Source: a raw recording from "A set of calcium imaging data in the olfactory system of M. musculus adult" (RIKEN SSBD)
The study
Two-photon GCaMP imaging in living adult mice of olfactory sensory neurons and of mitral/tufted cells in the olfactory bulb, under controlled nasal airflow. Trials vary airflow rate, odor, dilution, and periodic versus continuous airflow.

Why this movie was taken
It is one trial of many, not picked for its content: olfactory bulb, mitral/tufted cells (dendrites in glomeruli, inferred), GCaMP variant not recorded. Odor is benzaldehyde 1:100 with periodic airflow, one artificial sniff per 0.6 s (inferred from labels and, for airflow, signals). The "Bz-Val" in the file name is not explained. Both panels show the same 509 x 24 µm strip, 0.66 µm per pixel. Top: fluorescence in gray. Bottom: dF/F against the mean of 47-52 s; black no change, red +30%, yellow +80%, white +150% or more, blue -25%, cyan -50%. The 207 frames, 0.106 s apart, each average 3 scans and cover 47.0-68.8 s of a 76 s recording. Stimulus times are not recorded; onset near 54 s is inferred from sampled trials of the series. dF/F is blurred (4 µm), the detector offset is not subtracted, and motion and bleaching are uncorrected.

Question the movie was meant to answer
Does fluorescence in this strip change with the odor or with the sniff cycle, and if so where, when and in which direction?

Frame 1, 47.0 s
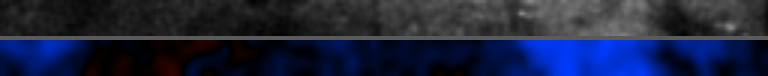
Mitral and tufted cells, the bulb's output neurons, each send an apical dendrite into usually a single glomerulus, where axons of sensory neurons sharing one odorant receptor excite them. Periglomerular and granule cells inhibit them, so an odor can raise or lower their firing. GCaMP brightens as calcium enters active dendrites, and it reports falling activity only where there is ongoing activity to lose. Each artificial sniff can itself drive the system: sensory neurons respond to airflow, partly mechanically, and known bulb activity often locks to the sniff. Benzaldehyde, probably arriving near 54 s, will test what odor adds to that rhythm.

Now, before odor, calcium is uneven along the strip. A brighter patch of neuropil about 90 µm wide, bounded by a darker gap and so probably one glomerulus, sits roughly a fifth below its own 47-52 s mean. Tissue at the far end of the strip and beyond the dark gap is also low, by about a tenth, while most of the stretch between lies close to its mean. The patch must therefore exceed this level later in the baseline, so its dendrites are probably already active without odor. This could be the trough of a sniff-locked cycle, but slow spontaneous activity or tissue motion would look the same in a single frame.

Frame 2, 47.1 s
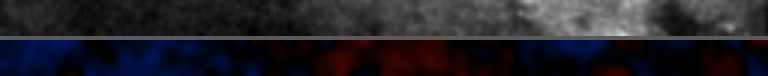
Calcium probably surged in the dendrites of the presumed glomerulus: within one frame, about 0.1 s, its neuropil climbed from roughly a fifth below its baseline mean to near that mean, with no odor expected yet. A rise this fast and shared across the patch suggests many mitral and tufted dendrites being excited together, as when airflow-driven sensory axons release glutamate in near synchrony. This favors the earlier idea of a sniff-cycle trough, now ending.

The neuropil beside it, toward the middle of the strip, and the tissue beyond the dark gap also rose, to slightly above their means. The dim opposite end recovered only about half of its deficit, and part of the stretch next to it slipped slightly, so the rise is not a uniform change in brightness. Glomeruli may differ in airflow drive or timing, but tissue shifting into focus could also brighten selected regions. Recurrence every 0.6 s would support sniff locking, though airflow-locked motion could repeat too.

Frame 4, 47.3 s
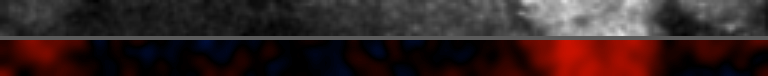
Calcium in the presumed glomerulus kept climbing, so its mitral and tufted dendrites are probably still being excited without odor. Its neuropil went from about its baseline mean to roughly a fifth above it, mostly within the first 0.1 s, then slowed as if nearing a peak. Trough to near-peak has taken about 0.3 s, half of one 0.6 s sniff, which fits airflow drive but does not yet show a repeat.

The dim opposite end, still below its mean a moment ago, rose to a more modest level just under a tenth above it and held there. The stretch beside it recovered only afterward, while the middle neuropil, slightly raised earlier, settled back to its mean. Glomeruli may therefore respond to airflow with different strengths and delays, perhaps shaped by local inhibition. Dark and bright landmarks in and near the patch hardly moved, which argues against sideways drift, though a shift in focal depth remains possible.

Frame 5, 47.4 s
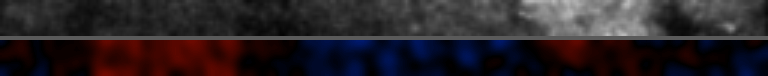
Excitation of the presumed glomerulus has probably ended, and a second region has become active out of step with it. In about 0.1 s the bright patch lost most of its rise, from roughly a fifth above its baseline mean to only slightly above it, so the slowing seen earlier was close to the peak. This fall is fast for GCaMP, whose signal usually decays more slowly than it rises, so a shift in focal depth may contribute, although nearby landmarks held their places.

The far end also fell back to near its mean. Beside it, a stretch about 95 µm wide rose as a block to about a tenth above its mean. Its glomerulus-like width and fairly sharp edges suggest a second glomerulus whose mitral and tufted dendrites peak later. Middle neuropil dipped slightly, by about 4%, below its mean, perhaps through inhibition or simply waning airflow drive. These opposite changes argue against uniform brightness drift, but no cycle has yet repeated.

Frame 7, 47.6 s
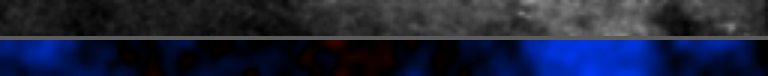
Calcium in the presumed glomerulus has fallen back to its starting trough, probably because airflow-driven excitation lapsed and its mitral and tufted dendrites cleared calcium. Its neuropil went from slightly above its baseline mean to roughly a fifth below, with the larger drop in the first 0.1 s and a smaller one after, like a decay nearing its floor. Trough to trough took about 0.6 s, one artificial sniff, and the far end also sank back to the low level it had at the start. This strengthens sniff locking, although a second rise is still needed.

The second presumed glomerulus stayed partly raised while the first was already below its mean, then fell to about its mean, which supports a real lag between them. Part of the middle neuropil recovered weakly, perhaps as inhibition eased, though this is close to frame-to-frame flicker. Landmarks in the bright patch stayed in place as it dimmed, but airflow-locked focal shifts remain possible.

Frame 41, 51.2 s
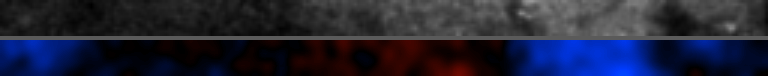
The airflow rhythm has persisted, probably with each artificial sniff still exciting the presumed glomerulus before odor. Its neuropil has now repeated the same cycle six more times, about every 0.6 s: from roughly a fifth below its mean to nearly a fifth above within 0.2 s, a peak lasting about 0.1 s, then back to trough, as again at 51.2 s. Peaks and troughs match those near 47 s, so the response shows no clear adaptation or loss of brightness.

The order across regions also recurs. The far end rises with the main patch, at about half its fractional size. The second presumed glomerulus is lowest at their peak and brightens about 0.2 s later. Middle neuropil swings only about 4% either side of its mean and leads by about 0.1 s, rising while the main patch is still in its trough; its weak recovery at 47.6 s, which I put near flicker, was therefore probably real. Different airflow timing or local inhibition could set these phases. The neuropil keeps both its position and its fine texture between peak and trough, so sniff-locked focal motion is an unlikely main cause.

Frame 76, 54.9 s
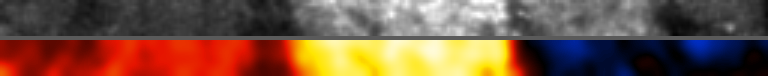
Benzaldehyde has probably reached the nose and strongly excited mitral and tufted dendrites in the middle neuropil, until now only weakly sniff-modulated. The airflow rhythm ran almost normally until 54.7 s, when this neuropil was slightly below its mean. It then rose to about a fifth above, and by 54.9 s to roughly double its baseline brightness. Its sharp borders and width of about 145 µm suggest one large odor-responsive glomerulus, or more likely two adjoining ones, since adult mouse glomeruli have a median effective diameter near 78 µm (PMC12686850). Sensory axons whose receptor binds the odor would drive them.

The second presumed glomerulus rose more modestly, to about 30% above its mean, and the far end brightened to about 20% while the main patch was still in its trough, breaking their usual phases. The gap beside the middle region rose less than the second glomerulus beyond it, so scattered light alone is unlikely. The main patch merely began its usual climb, showing neither odor excitation nor suppression yet. This selectivity argues against motion.

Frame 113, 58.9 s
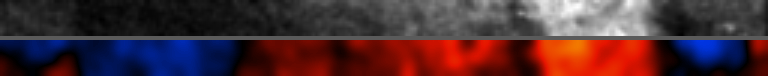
Mitral and tufted activity has redistributed: the large benzaldehyde response has waned, while the main glomerulus stays more excited than before odor. The middle neuropil peaked near 130-150% above its mean at about 55.2 s and has fallen to about 2-30%. Receptor adaptation, presynaptic inhibition of sensory axons or waning odor could explain this; odor offset is unknown. Its half nearer the main patch stays brighter, with a step midway, favoring two adjoining glomeruli. The main patch joined within about 0.2 s, reached 60% by 55.7 s, and now swings from about 7% below to 43% above its mean.

Odor has also changed when regions fire within the sniff. The middle neuropil, which led the main patch by about 0.1 s, now peaks about 0.1 s after it; the main patch peaks about 0.08 s later than before and the far end about as much earlier. Odor-specific sensory timing could do this, since glutamate onset onto these dendrites varies among glomeruli and odors (PMC8059884).

The second presumed glomerulus fell below its mean by 55.4 s, now by about 10%, and lost nearly all its sniff rhythm. In other work such suppression usually accompanied reduced glutamate input (PMC8059884), so weakened sensory drive is as likely as local inhibition. Its fractional loss is understated because it is dim and the detector offset remains. Most tissue beyond the dark gap is also low, but its outer edge has stayed about 10-15% raised. These opposing shifts make bleaching or sideways motion poor sole explanations.

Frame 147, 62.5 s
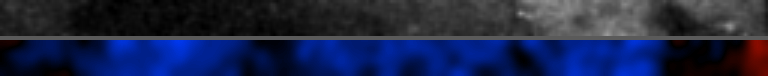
Benzaldehyde has probably ended near 61 s, giving way to depressed activity in the central glomeruli. Until about 60.5 s the main patch kept pulsing, more weakly, about 7% below to 30% above its mean, while the middle neuropil faded to baseline. The sniff rhythm then broke for one cycle. The main patch's mitral and tufted dendrites skipped a trough, holding about 25% above from 60.6 to 61.0 s, then fell to about 19% below by 61.4 s. The far end missed a peak, and tissue beyond the dark gap jumped from about 9% below to 13% above. A switch of odor or airflow could cause such a joint break; stimulus times are unknown.

The rhythm resumed close to its pre-odor timing, with the middle neuropil again leading, now by about 0.15 s, which ties the earlier phase reversal to odor. The middle swings from about 12% below to 5-10% above its mean, more than before odor. The main patch now swings only from about 26% below to 5% below, roughly half its pre-odor range. Adapted sensory axons, reduced glutamate release or lingering inhibition could remain. The second presumed glomerulus stays about 14% low and nearly without rhythm.

Tissue beyond the gap now reaches about 14% above its mean in step with the main patch, and the far end again pulses about 10% above its own. This argues against lasting airflow failure or uniform bleaching. The main patch's fine texture changed slightly at the break, so a small focal shift could contribute.

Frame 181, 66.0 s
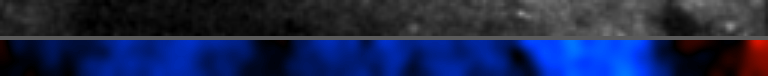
Sniff-driven excitation of the main glomerulus has weakened further instead of recovering. Its mitral and tufted dendrites now swing only from about 30% below their baseline mean to about 15-20% below, so their peak has fallen more than their trough. That pattern suggests troughs near resting calcium and a loss of sniff-evoked drive; bleaching alone should lower peak and trough in proportion. Lasting sensory adaptation, reduced glutamate release or local inhibition could be responsible. A bright spot on the patch's border keeps its brightness and place, which makes a focal shift less likely without excluding it.

The airflow still works: the far end and the tissue beyond the dark gap each peak about 10-15% above their means, nearly in step with the main patch. The middle neuropil still leads, by about 0.17 s, rising briefly from about 12% below its mean to just above it in its half nearer the main patch. Its swing remains larger than before odor, so weakened rhythm is not general. The second presumed glomerulus remains about 14% low without clear rhythm, so its suppression shows no recovery.

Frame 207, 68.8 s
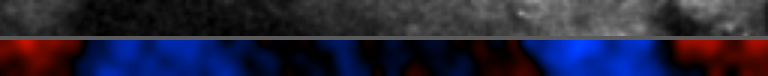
Sniff-driven activity has settled into a new, uneven state by the last frame instead of returning to its pre-odor pattern. The main glomerulus still swings only from about 30% below its baseline mean to about 15-20% below, as near 66 s, so its loss of drive has levelled off without visible recovery. The second presumed glomerulus stays about 14% low without clear rhythm. Lasting inhibition or reduced sensory input could hold both down; bleaching may lower their brightness but would not erase a rhythm, and the far end and dark gap have not dimmed.

The middle neuropil still leads: its mitral and tufted dendrites rise from about 12% below to near their mean while the main patch is in its trough. Its half nearer that patch goes slightly above, as it has since the rhythm resumed after 61 s, so this is no new recovery. The far end and tissue beyond the dark gap still peak about 10% above their means, confirming airflow. The outer edge of that tissue stays about 10-20% raised all cycle, as it has since the odor response began, which suggests sustained activity more than slow drift, although a focal shift is not excluded.

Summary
Sensory axons excite mitral and tufted dendrites within glomeruli, local interneurons restrain them, and GCaMP reports the resulting calcium. From 47 s, before odor, the main presumed glomerulus swung about 20% either side of its mean with each 0.6 s sniff. The far end rose with it, a second presumed glomerulus peaked about 0.2 s later, and the middle neuropil led weakly by about 0.1 s.

At about 54.8 s, probably as benzaldehyde arrived, middle dendrites brightened abruptly, peaking near 130-150% and declining to baseline by about 60 s, a course that could reflect adaptation, inhibition or fading odor. The main glomerulus joined within 0.2 s and reached 60%, while the second reversed from brief excitation to suppression. The middle then peaked after the main glomerulus instead of before it. Near 61 s the rhythm broke for one cycle, probably at odor offset; the lead of the middle returned, but the main glomerulus stayed low with a weakened rhythm and the second about 14% low. Neither recovered by 68.8 s, although the far end kept pulsing.

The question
Yes, fluorescence changes with both sniff and probable odor; the movie answers this clearly for where, when and direction, but only partly for cause. Sniff rhythm appears as opposite regional phases at 47.0 and 47.4 s and a steady 0.6 s repeat until odor. The odor-period change is a rise centered in the middle neuropil from 54.8 s, a raised main glomerulus and lowered second one, altered sniff phases, then depression of the main and second glomeruli after 61 s. Odor timing is inferred and no odor-free trial is shown. Tissue position and texture match at sniff peak and trough, so motion is an unlikely main cause of the rhythm; a small focal change near 61 s is not excluded. Regions that keep their mean make general bleaching a poor explanation. Fractional changes are understated in dim regions, so their sizes should not be ranked.

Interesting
1. Neighboring glomeruli follow the sniff at different phases, and odor shifts them: the middle peaks about 0.25 s later, the main about 0.08 s later and the far end about 0.08 s earlier, then timing returns close to its pre-odor pattern. Receptor-specific airflow and odor drive, or inhibition, could set this order. I am fairly sure of the shifts, unsure of the cause. Vary airflow rate and odor, image sensory axons in the same glomeruli and include a calcium-insensitive fluorophore.

2. The second presumed glomerulus turns from excitation to suppression within about 0.5 s and loses some 90% of its rhythm for at least 13 s. Elsewhere, suppressed dendrites nearly always showed reduced glutamate input (PMC8059884), and suppression persisted under GABA-B block (PMC8578712), so reduced sensory firing deserves weight beside lateral inhibition. I am confident of the reversal, less of the mechanism. Compare sensory-axon calcium or glutamate release in this glomerulus, and record until recovery.

3. After odor, the main glomerulus keeps only about a third of its sniff swing, whereas the middle's swing grows by more than half, with deeper troughs. Sniff drive may therefore be altered differently in each. I am fairly sure, since bleaching cannot enlarge a swing, but one trial cannot show that odor is the cause. Compare repeated odor and clean-air trials.

